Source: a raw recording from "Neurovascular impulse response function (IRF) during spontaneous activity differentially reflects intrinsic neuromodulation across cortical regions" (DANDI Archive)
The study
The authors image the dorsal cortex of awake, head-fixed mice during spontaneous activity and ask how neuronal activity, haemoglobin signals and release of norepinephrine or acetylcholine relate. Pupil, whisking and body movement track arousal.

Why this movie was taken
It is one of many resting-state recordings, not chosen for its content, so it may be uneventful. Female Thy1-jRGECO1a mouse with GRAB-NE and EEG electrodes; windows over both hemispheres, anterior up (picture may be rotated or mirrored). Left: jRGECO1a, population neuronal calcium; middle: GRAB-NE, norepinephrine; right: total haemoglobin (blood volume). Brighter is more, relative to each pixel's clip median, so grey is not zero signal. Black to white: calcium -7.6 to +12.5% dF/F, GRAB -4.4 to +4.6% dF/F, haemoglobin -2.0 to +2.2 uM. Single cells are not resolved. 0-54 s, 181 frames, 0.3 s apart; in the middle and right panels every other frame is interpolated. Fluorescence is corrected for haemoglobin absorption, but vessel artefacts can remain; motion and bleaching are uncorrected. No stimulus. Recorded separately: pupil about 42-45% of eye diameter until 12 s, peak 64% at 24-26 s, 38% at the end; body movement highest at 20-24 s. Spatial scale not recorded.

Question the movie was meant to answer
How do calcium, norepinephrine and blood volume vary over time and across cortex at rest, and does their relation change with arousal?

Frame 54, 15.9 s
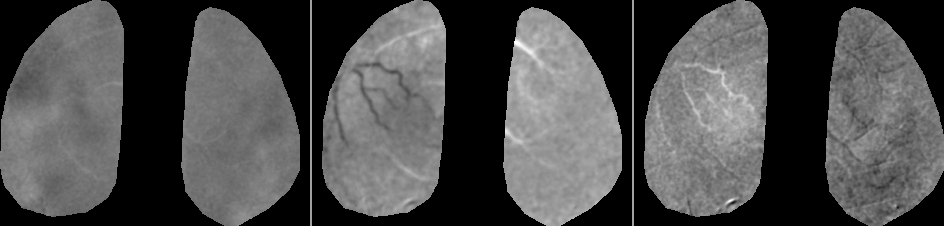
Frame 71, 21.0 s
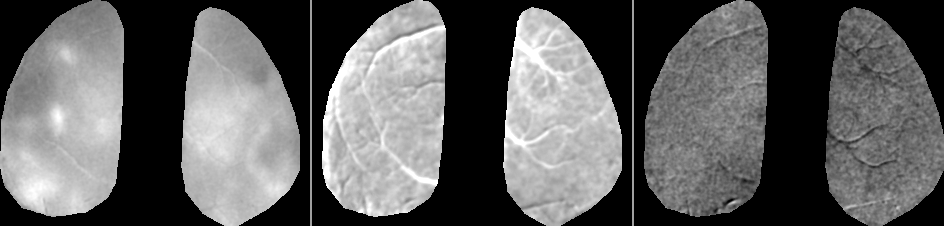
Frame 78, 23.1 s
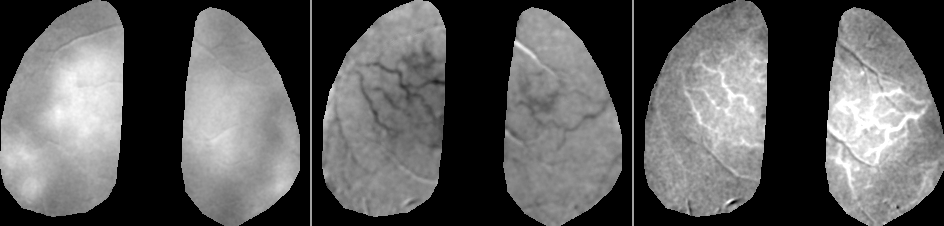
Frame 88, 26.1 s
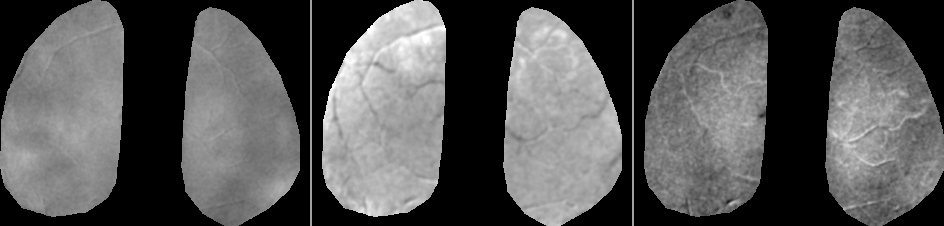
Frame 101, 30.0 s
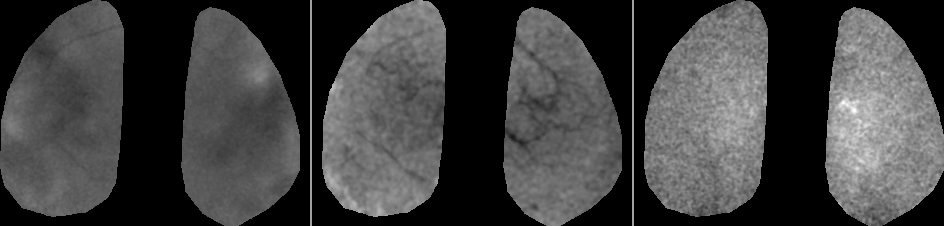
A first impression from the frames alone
Posterolateral neurons are strongly active during movement but their tissue shows no matching hyperaemia. Seen: jRGECO1a is high in posterolateral patches at 21.0, 21.6, 23.1 and 24.6 s, clearest on the close-up side and with a far-side partner at 24.6 s. In the 23.1 and 24.6 s haemoglobin frames, the bright arteries and tissue are central-medial, and close-up-side posterolateral tissue stays much darker. The notes compared hemispheres but not these two territories. Known from other work: activity dilates arterioles and norepinephrine can constrict them. Inference: the balance may differ by area, with constriction or weak dilator drive cancelling the response posterolaterally. Lower peak calcium there, or a steep threshold for dilation, are simpler alternatives.

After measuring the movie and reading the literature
Active posterolateral cortex gains less blood than centre
In both movement-related arousals of one recording, posterolateral cortex was about 75-85% as active as central cortex but gained only about a quarter to a third as much blood; at equal activity a shortfall remained only in the left hemisphere, and it was not consistent in other movies.

The test the claim most needs, equal calcium compared in both territories, came out against it outside one place. In the main movie the right hemisphere shows no consistent deficit (-0.15 to +0.20 uM). In four other movies posterolateral blood volume was lower in 5 of 17 hemisphere-peaks, higher in 6 and about equal in 6. Adrenergic blockade and long-run kernel fits could not be run.

What the reader saw is nevertheless there. During both arousals of this recording, on both sides, discrete posterolateral patches are active while the strong blood rise is central-medial. Relative to 5-11 s, posterolateral calcium was 0.74-0.83 of medial and blood volume 0.23-0.37. Non-vessel pixels, non-interpolated frames and other region borders give the same picture. The only later blood maximum, near 32 s, is shared with medial cortex, so a separate delayed response is unlikely.

Much of the contrast needs no regional peculiarity. Blood volume follows calcium across cortex along a line that crosses zero near 3%, so a moderately smaller calcium rise yields a much smaller blood rise. That suffices for most of the right side. On the left a deficit remains at matched calcium in 2 of 2 events, 0.19-0.55 uM depending on baseline. Scaling by each pixel's response to hemisphere-wide blood fluctuations leaves 0.15-0.41. Blood spreading from the medial core, optical gain at the window edge, or a true difference in coupling could account for the rest; these are not separated.

Two readings were weakened by measurement. Arousal does not switch coupling off: left posterolateral local gain was higher in the aroused than the quiet epochs (0.159 v 0.064). And extra noradrenergic constriction there is untested: GRAB mirrors blood volume at zero lag in this mouse (r -0.83), and the medial GRAB fall coincides with dark arteries. The GRAB rise before the blood response was similar in both territories. The direction of the later GRAB difference would fit constriction, but cannot be trusted.

A dissociation of activity and blood volume outside limb cortex during locomotion is already published for frontal cortex (PMC6893036), and the dataset abstract reports region- and arousal-dependent coupling. Against this, PMC11792086 found more oxygenated inflow in visual and sensory than motor and retrosplenial areas at rest. What is left as new is a single-mouse, left-sided posterolateral remainder from two events in one run.

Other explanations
(a) Stronger norepinephrine constriction posterolaterally, about 0.1: not testable here. GRAB mirrors HbT at zero lag (r -0.83 main; -0.64, -0.62 same mouse; -0.22 mutant mouse), though Thy1_335 (-0.19) and Thy1_306 (0.05) do not, a check. Lower medial GRAB at 22.8-25.2 s (left -1.03 v +0.71) is in the direction this rival predicts but coincides with dark arteries, so may be haemoglobin residue. Before the blood rise GRAB rose about equally (1.10 v 1.29 left, 0.97 v 1.28 right). (b) Delayed local hyperaemia, about 0.05: the only later maximum is shared with medial cortex. (c) Vascular spread, about 0.35 as contributor: calcium-matched medial pixels adjoin the dilated core. Blurring calcium brings the left residual from -0.06 to about 0 in event 2 but only from -0.35 to -0.25 in event 1; on the right event 1 residuals are positive (0.17 to 0.30), a check. (d) Optical gain, edge or focus, about 0.35 as contributor: scaling removes part of the left deficit. (e) Calcium inflated by residual haemoglobin or motion correction, about 0.1: patches are discrete.

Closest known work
Nearest: PMC6893036 (opened, passages): during locomotion blood volume rises in forelimb/hindlimb cortex but is unchanged or slightly lower in frontal cortex, although spikes and gamma power were measured in both; the authors call coupling region-specific. Same kind of dissociation; region and method differ. Left as new: only a posterolateral site seen with calcium imaging, with a one-sided remainder. PMC7556878 (opened, passages): cites Gao 2015, arteries inside limb cortex dilate more in locomotion than those just outside. PMC11792086 (opened, passages): resting coupling differs by region, but sensory and visual areas had more HbO influx than motor and retrosplenial; auditory was left out. PMC4922613 (opened, passages): local plus global haemodynamics, the global part correlating with pupil, compatible with a shared offset. PMC10923894 and PMC11931294: abstracts only.

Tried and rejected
State-dependent uncoupling: rejected by the quiet/aroused split (left posterolateral r 0.22 quiet, 0.43 aroused; medial 0.37, 0.95), although gain in quiet epochs itself ranged from 0.016 to 0.202. General posterolateral rule: not upheld by other movies. Large vessels alone: rejected. Interpolated frames and region borders: results unchanged. Gamma-kernel maps pick the shortest kernel in most movies and are not trusted. Calcium+NE regression rejected as evidence on constriction because GRAB may carry haemoglobin. First panel split misaligned, replaced in a check. Neighbouring pixels are not independent, so no p value.
Projection, averaging, excerpting: not a projection, but each pixel sums light over depth and scatter. Clip-median subtraction and baseline choice change the ratio and could enlarge the apparent mismatch, but the left deficit survives four baselines. Smoothing blends medial blood into neighbours. The excerpt holds only two arousals of one run.

